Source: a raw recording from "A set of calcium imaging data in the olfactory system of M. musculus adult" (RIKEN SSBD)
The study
In vivo two-photon GCaMP imaging (Olympus FV1000) at several stages of the adult mouse olfactory system, comparing activity during different nasal airflows and during odors at several dilutions.

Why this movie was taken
It is one of many trials, here octylamine 1:100 with periodic airflow, one artificial sniff per 0.6 s; companion trials use continuous airflow. Odor, dilution and airflow are inferred from file labels (airflow also from the series' signals). The target is mitral/tufted cells, inferred to be their dendrites in glomeruli; GCaMP variant not recorded. Both panels show the same 509 x 24 µm strip, 0.66 µm per displayed pixel. Top: fluorescence (gray), lightly smoothed. Bottom: dF/F against the mean of 47-52 s, 4 µm blur; black no change, red +30%, yellow +80%, white +150% or more, blue -25%, cyan -50%. 207 frames, 0.106 s apart, each the mean of 3 scans, cover 47.0-68.8 s of a 76 s recording. Odor onset, about 54 s, is only inferred; no stimulus or breathing trace exists. No motion or bleaching correction or detector-offset subtraction. The trial was not chosen for its content and may be uneventful.

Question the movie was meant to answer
Does fluorescence along the strip change around the inferred odor time under periodic airflow, and if so where, when and in which direction?

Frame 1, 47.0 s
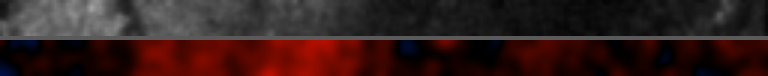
The strip crosses what are probably several olfactory bulb glomeruli, where mitral and tufted cells spread their apical dendritic tufts. Each glomerulus collects axons of olfactory sensory neurons expressing the same receptor, and these release glutamate there. The tufts depolarize, calcium enters and GCaMP brightens, while periglomerular and short-axon cells provide inhibition that can limit or suppress the response. Each artificial sniff, one per 0.6 s, should deliver a pulse of input. In other work, airflow alone also drives mechanosensitive sensory neurons, and about half of glomeruli respond to it [PMC13116878], so these cells may follow the sniff rhythm without odor. The trial asks what octylamine, an amine, adds to that rhythm from about 54 s, and in which glomeruli.

This is before the inferred odor, yet the tufts are not uniformly quiet. The brightest neuropil, at one end and bounded by a dark gap, sits near its own baseline. The moderately bright stretch beyond that gap, roughly 150 µm long and so perhaps one or two glomeruli, is about 13–16% above its 47–52 s mean. Its calcium must therefore fall below this level at other times in that window. An airflow-driven or spontaneous peak would fit, as could slow drift or tissue motion; one frame cannot separate them. The dim remainder shows only weak, patchy deviations, where low signal makes dF/F noisy.

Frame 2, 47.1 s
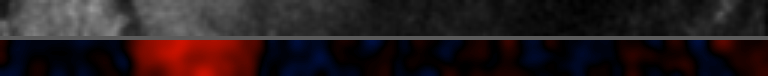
The stretch that was elevated together has split into two units, probably two neighbouring glomeruli with separate receptor input. In the one beside the dark gap, roughly 80 µm long, the mitral/tufted tufts stay above their mean and rise slightly further, from about +13% to +18%. Their neighbour, also about 80 µm long, falls from about +16% to just below its mean. The sharp border between them and their size fit glomeruli, whose median effective diameter in adult mice is about 78 µm [PMC12686850]; tufts within one glomerulus share sensory input. This favours two glomeruli over one, and argues against slow drift as the explanation for the earlier elevation.

If airflow drives both, they may peak at different phases of the sniff, but repeated cycles must show that. The neighbour's fall within 0.1 s is fast for calcium clearance and GCaMP decay, so a brief axial tissue movement could contribute. The brightest neuropil and the dim remainder stay near their means. All this precedes the inferred odor.

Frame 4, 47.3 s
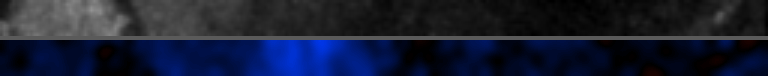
Both neighbouring glomeruli are now in the falling phase, one after the other, as expected if their mitral/tufted tufts receive pulsed input with different timing. The farther glomerulus, already at its mean, drops to about 16% below it by 47.2 s and stays there. The one beside the dark gap falls later, from about +18% to +3%, then to roughly 7% below its mean. This lag of about 0.1 s supports the earlier idea of different phases, though only part of one 0.6 s cycle has been seen.

Calcium extrusion and buffering after sensory input wanes probably drive the fall. Values below the mean need not signify inhibition: the reference averages peaks and troughs, so a trough between pulses lies below it. Periglomerular inhibition could still hasten the fall.

The brightest neuropil keeps its structure in place and dims only slightly, which argues against a large lateral shift; axial movement could still contribute to the weak, strip-wide dimming.

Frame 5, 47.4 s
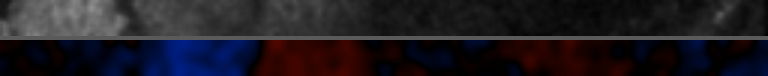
The farther glomerulus has begun a new rise while its neighbour beside the dark gap is still falling. Within about 0.1 s, its mitral/tufted tufts go from roughly 16% below their mean to about 7% above it, across the whole unit and up to a sharp border. Such a joint rise probably reflects a fresh volley of shared sensory glutamate, with calcium entering through NMDA receptors and voltage-gated channels. The neighbour deepens its trough slightly, from about −7% to −9%.

Opposite changes in adjoining glomeruli strengthen the case for different phases and weaken uniform axial movement as the cause. A rise about 0.4 s after the last elevated frame could fit a 0.6 s sniff cycle, but the peak has yet to be seen and no airflow trace confirms it.

The brightest neuropil stays near its mean. A patch in the dim stretch turns weakly positive, perhaps another glomerulus, but this is close to noise.

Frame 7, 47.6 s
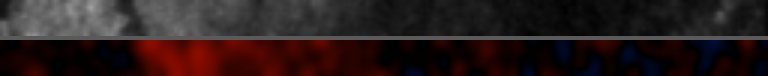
The two neighbouring glomeruli are completing a cycle, with the farther one again leading. Its mitral/tufted tufts peak at 47.5 s, roughly 16% above their mean, and by 47.6 s are already declining. The glomerulus beside the dark gap climbs from its trough to near its mean at 47.5 s, then to about +13% at 47.6 s. Both are elevated together again about 0.6 s after the first frame, matching the artificial sniff period. This supports airflow-locked input before odor, although one repeat does not prove it.

The lag of about 0.1 s, now present on both rise and fall, probably reflects different latencies of sensory firing, perhaps shaped by periglomerular inhibition. Their staggered timing makes a shared tissue movement a poor explanation.

The brightest neuropil rises only slightly at 47.5 s and returns to near its mean, so any airflow drive there is weak in proportion to its resting fluorescence. The weakly positive patch in the dim stretch persists to 47.5 s, then fragments, and remains uncertain.

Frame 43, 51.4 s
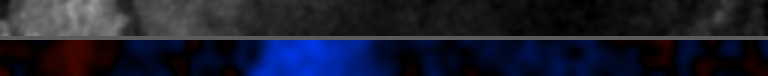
The mitral/tufted tufts are still following the sniff rhythm about six cycles later and before the inferred odor, and airflow is now the likely driver: the two neighbouring glomeruli cycle regularly at about 1.67 per second, the sniff rate, whereas in companion trials with continuous airflow the same glomeruli show no such rhythm. The farther glomerulus again leads: its tufts jump from about 15% below their mean at 50.9 s to +11% at 51.0 s, peak near +18% at 51.1 s, then fall back to about −18% by 51.4 s. A joint rise and fall suits a synchronous glutamate volley followed by clearance.

The glomerulus beside the dark gap bottoms at 51.0 s and peaks at 51.3 s, so its order holds, usually about 0.14 s behind. It reaches only about +9%, versus +18% at 47.1 s. Variable drive or adaptation could explain this.

The brightest neuropil, which I called weakly driven, swings from about −5% to +10%, peaking at 51.3 s, but less regularly than its neighbours. The patch in the dim stretch weakly tracks the farther glomerulus cycle after cycle, strengthening the case that it is another airflow-responsive unit.

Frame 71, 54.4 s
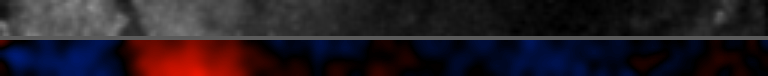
The mitral/tufted tufts still follow the sniff rhythm across the inferred odor onset, with no clear octylamine response yet. The farther glomerulus again leads: its tufts rise from about −18% at 53.9 s to +23% at 54.1 s, within their earlier range. They return to near their mean by 54.3–54.4 s, without the deep trough seen 0.3 s after the 51.1 s peak, perhaps because some input or calcium persists.

The glomerulus beside the dark gap bottoms at 54.0 s and is still climbing at 54.4 s, near +19%. That is no higher than at 47.1 s, but it trails its neighbour's peak by at least 0.3 s rather than 0.1–0.2 s. Early odor-evoked input could prolong this rise; cycle-to-cycle variation is equally possible.

The brightest neuropil reaches only about +4% at 54.1 s, then falls to about −7% while the adjacent glomerulus rises, so its 51.3 s peak does not define a fixed phase. Periglomerular inhibition or weaker input could explain the dip. The dim patch again tracks the farther glomerulus, supporting a responsive unit.

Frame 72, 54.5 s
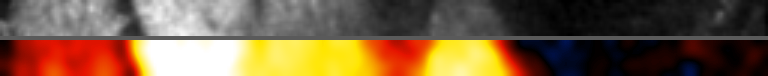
Octylamine probably now reaches the sensory neurons, and their volley strongly excites several glomeruli together. In the one beside the dark gap, the mitral/tufted tufts leap from near +20% to about +150% or more within about 0.1 s. The farther glomerulus jumps from around its mean to about +90%, and a rounded unit in the dim stretch, about 55 µm wide, goes from slightly below its mean to about +105%. All far exceed every airflow peak seen so far. Such speed suggests synchronous glutamate release, with NMDA-receptor and spike-driven calcium entry.

The 54.4 s rise beside the gap may have been the response's leading edge. The usual lead of the farther glomerulus is not evident.

The formerly brightest neuropil reverses from about −7% to +30%, so its dip was not lasting suppression. The opposite end stays near its mean, and structures hold their places, which favours receptor-selective drive over tissue movement. Weaker signal between units may be spillover of light or sparser dendrites.

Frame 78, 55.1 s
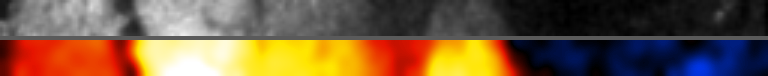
Octylamine input arrives in pulses about 0.6 s apart, and the glomeruli respond at different times within a cycle. Companion trials with continuous airflow show the same pulses, so the odor supply itself is probably pulsed and sniffing need not be what divides it. The farther glomerulus falls from about +90% to its mean by 55.0 s, then jumps to about +80%; the rounded unit peaks at 54.6 s, near +145%, drops to +30% and rebounds together with it. Their tufts thus largely clear calcium between volleys. Beside the gap, the tufts stay near +100% before rising again, so firing or calcium probably outlasts each pulse.

The formerly brightest neuropil is a strong late responder: it reaches about +140% at 54.7 s and is still falling at 55.1 s while the others rise. Slower receptor activation or early periglomerular inhibition could delay it.

A small zone between the farther and rounded units also peaks late, at about 54.7 s, so spillover alone, as I suggested, does not explain its signal. The opposite end falls to about −9%, several times its resting fluctuation, and it dips after odor onset in all three companion trials too; odor-evoked suppression is therefore likely.

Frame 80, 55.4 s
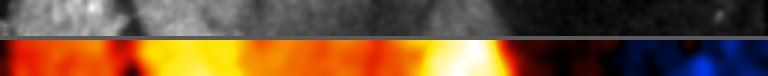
The second octylamine volley is passing its peak, and the glomeruli that rose together at 55.1 s now separate. In the rounded unit, the mitral/tufted tufts climb from about +80% to +150% or more at 55.3 s, about 0.6 s after their first peak, which fits the sniff period, then start to decline. The farther glomerulus holds near +80–85% before falling to about +50%, while the one beside the dark gap declines from about +135% to +80%. Sensory input is probably waning in all three, with calcium extrusion driving the fall.

The formerly brightest neuropil stays near +40% about 0.6 s after its +140% peak, so its strong late response has not repeated on schedule. Receptor adaptation, presynaptic inhibition of sensory terminals or a longer delay could explain this.

The dim tissue bordering the rounded unit moves from slightly negative to about +5%, so the suppression does not extend to it. The far end holds at about −8%, steadily below its mean while the active glomeruli rise and fall, as a slow or tonic inhibition would predict.

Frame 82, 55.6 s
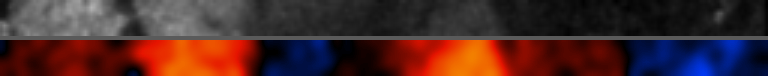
The glomeruli are emptying of calcium after the second octylamine volley, each to a different depth. In the rounded unit, the mitral/tufted tufts fall from about +140% to +50% in 0.2 s. The farther glomerulus drops from about +50% to just below its mean, though not as deep as its pre-odor troughs of about −15 to −18%. Waning sensory glutamate and calcium extrusion probably suffice; inhibition could hasten the fall.

Beside the dark gap, the tufts decline more gradually, from +80% to about +40%. They held near +100% in the previous trough, so the outlasting activity I proposed there was at least not maintained across cycles; adaptation or growing inhibition could shorten it.

The formerly brightest neuropil sinks from +40% to about +10% without a second large peak, which weakens my longer-delay explanation and favours adaptation or presynaptic inhibition.

The dim tissue bordering the rounded unit creeps up to about +10% as that unit fades, so simple light spillover cannot explain it; a weak, late input might. The far end has deepened slightly to about −11%. Motion or bleaching is a poor explanation, because the same region dips after odor onset in every companion trial, but inhibition remains an inference.

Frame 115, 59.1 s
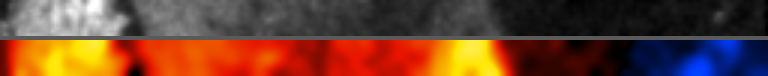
More than four seconds after it began, the octylamine response persists as a volley every 0.6 s, with the glomeruli peaking in sequence. From a shared trough at 58.6 s, the farther glomerulus starts first, its mitral/tufted tufts leaping from about −3% to +86% by 58.7 s, but it and the one beside the dark gap peak together at 58.9 s (+110–115%). Over these cycles their lag is only about 0.03 s, against about 0.14 s before odor, so the airflow-era order has barely begun to return; strong odor drive probably recruits both almost at once. The rounded unit and the brightest neuropil peak at 59.0 s, the latter steadily about 0.12 s behind the farther glomerulus. Sensory latency or early inhibition could set this stagger.

The brightest neuropil again reaches about +80–85% at 58.3 and 59.0 s, as it has on most volleys since 56.5 s, so the adaptation or presynaptic inhibition I favoured at 55.6 s was not lasting. Its trough stays near +20% and the rounded unit's near +30%, whereas the two leaders empty to just below their means, arguing against persistent firing there.

The far end has sunk to about −10 to −16%, deepest around its small bright structures, through every phase. All three companion trials repeat this odor-timed dip, so tonic inhibition is more likely than drift or bleaching.

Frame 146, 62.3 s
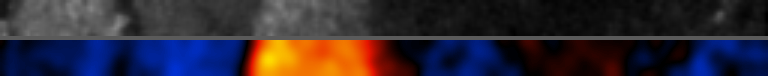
The octylamine response has stopped, and the farther glomerulus has restarted with its own strong pulse at each sniff. After the tenth odor volley, at 60.0–60.1 s, every responding glomerulus fell by 60.5 s. The farther one missed the next sniff and sank to about −28% at 61.0 s, below its pre-odor troughs. It then fired again: its mitral/tufted tufts reach +60% at 61.3 s and +83% at 61.9 s, empty to their mean by 62.2 s and rise again by 62.3 s. Pre-odor airflow peaks reached only about 15–24%.

This silent gap makes it a new phase rather than a narrowed odor response. In both continuous-airflow companions the farther glomerulus stays silent after the odor, while the other periodic trial repeats the pulses. Airflow pulses are therefore probably needed, and a temporary enhancement of mechanosensory input, or rebound from the preceding suppression, fits best. Residual octylamine carried by each sniff remains possible, since some receptors detect amines at very low concentrations [PMC6056506], but steady airflow with lingering odor should also have excited this glomerulus.

Beside the dark gap, the tufts sink to about −29% at 61.6 s, then regain a weak sniff rhythm, up to about −2% at 62.0 s, 0.1 s after the farther glomerulus. The brightest neuropil and rounded unit sit about 5–13% below their means. Similar dips in the companions make adaptation or inhibition more likely than bleaching.

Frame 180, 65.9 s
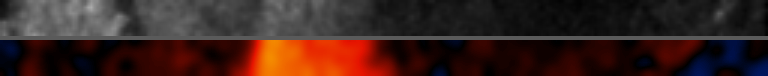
The enhanced sniff response has spread to the glomerulus beside the dark gap as its post-odor depression lifted. Its mitral/tufted tufts climb from about +23% at 62.6 s to peaks of +44–47% at 63.2–64.4 s, more than twice their pre-odor maximum of about 18–19%, then ease to +35% at 65.6 s. Airflow-driven input has thus not merely recovered but overshot. Sensory adaptation or lateral inhibition could have held it down longer here, and its reversal argues against bleaching.

In the farther glomerulus, the tufts peak near +93% at 62.5 s, then lose height almost sniff by sniff to +60% at 65.4 s, still about three times their pre-odor peak. They empty to just below their mean by 65.7 s and rebound by 65.9 s. A smooth decay over several seconds suits an enhancement that wears off, or residual odor washing out; the absence of these pulses under continuous airflow favours the former. The farther glomerulus leads its neighbour by 0.1–0.2 s again, so the pre-odor order, nearly lost during the odor, is back.

The brightest neuropil and rounded unit have returned to near their means without a clear sniff response, so the enhancement is confined to the two glomeruli that followed airflow most strongly before odor. The far end has recovered to about its mean.

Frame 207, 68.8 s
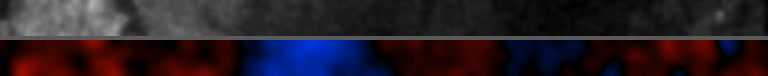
The farther glomerulus is approaching its pre-odor airflow response as its post-odor enhancement wears off. Its mitral/tufted tufts lose height at nearly every sniff, from +51% at 66.0 s to +30% at 68.4 s, and then empty to about −14% by 68.7–68.8 s. Pre-odor peaks were about 15–24% and troughs −14 to −19%, so the trough has recovered but the peak is still slightly high. Because the trough deepened while the peak fell, a sustained calcium component has probably faded along with the extra drive per sniff.

Beside the dark gap, the enhanced rhythm fades from +29% at 66.3 s to +22% at 66.9 s and is then lost: the tufts stay near +5–12%, without even their pre-odor swing. Calcium that stays slightly raised without pulses suggests weaker or less synchronous input, though baseline drift is possible.

The brightest neuropil drifts slightly above its mean, touching +16% at 68.1 s, without a fixed rhythm. The rounded unit settles about 5–13% above its mean. The companion trials also show this late rise, under either airflow, so it is probably a slow aftermath of the odor rather than an airflow response.

The far end overshoots to about +5–10%, so irreversible bleaching cannot explain its earlier dip; relief from inhibition would fit.

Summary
Mitral/tufted cells spread apical tufts in glomeruli, where sensory neurons sharing a receptor release glutamate; the resulting calcium entry brightens GCaMP. From 47 to 54.4 s, two neighbouring glomeruli cycled about every 0.6 s with the artificial sniff, by about ±10–20%, the farther one leading by about 0.14 s. At 54.5 s, probably as octylamine reached the sensory neurons, these two and a rounded unit jumped to about +90% to +150% or more within 0.1 s. The brightest neuropil followed at 54.7 s. About ten volleys, 0.6 s apart, then drove all four until about 60.3 s. Sensory volleys probably loaded the tufts with calcium, and extrusion partly emptied them between pulses. All four then fell. The farther glomerulus missed one sniff, restarted at 61.2 s and reached +93% at 62.5 s; the one beside the dark gap sank to −29% before joining in, with peaks up to +47% at 63.8 s. Both enhanced rhythms faded, and by 68.4 s the farther glomerulus peaked at only +30%.

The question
Yes: fluorescence rises abruptly at 54.5 s, near the inferred onset. The 54.5 s frame shows it in the glomerulus beside the dark gap, the farther glomerulus and the rounded unit; the brightest neuropil peaks slightly later. The 47.0 and 47.6 s frames show the much smaller airflow rhythm, which is absent in continuous-airflow companions, and 59.1 s shows the maintained response. Decreases are weaker but repeatable: the far end at about −10 to −18% during odor, and the responding glomeruli just after it. All three companion trials show both. The movie answers where, when and in which direction; without a stimulus trace or blank trial, attribution to octylamine is strong but inferred, and inhibition as the cause of the decreases is not shown.

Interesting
1. After the odor, two glomeruli answered each sniff far more strongly than before it, for about 5–7 s. The other periodic trial repeats this; neither continuous-airflow trial shows these pulses, so airflow pulses are probably required. A temporary enhancement of mechanosensory input or rebound fits better than lingering octylamine alone, although sniff-carried residue is possible. Effect: fairly sure; cause: a guess. Test by switching airflow mode at odor offset, monitoring odor concentration and imaging sensory terminals.

2. The rounded unit fell about 10% below baseline from about 61.5 s and recovered by about 65 s, and the far end dipped throughout the odor. Sensory adaptation, lateral inhibition or a fall in tonic firing could cause these. Decreases: fairly sure, being repeated across trials; mechanism: unsure. Test by imaging sensory terminals alongside the tufts with a calcium-independent reference, and by blocking GABA receptors.

3. Glomeruli peaked at different phases. Octylamine cut the farther glomerulus's lead from about 0.14 s to near zero; it crept up to only about 0.03 s by the last volleys and returned fully after the odor, by about 63 s. The brightest neuropil stayed about 0.12 s late through the odor, though its large first peak was not matched again. Timing may carry odor information. Staggering: fairly sure; meaning: speculative. Test with faster scanning, a recorded airflow trace, several odors and many trials.

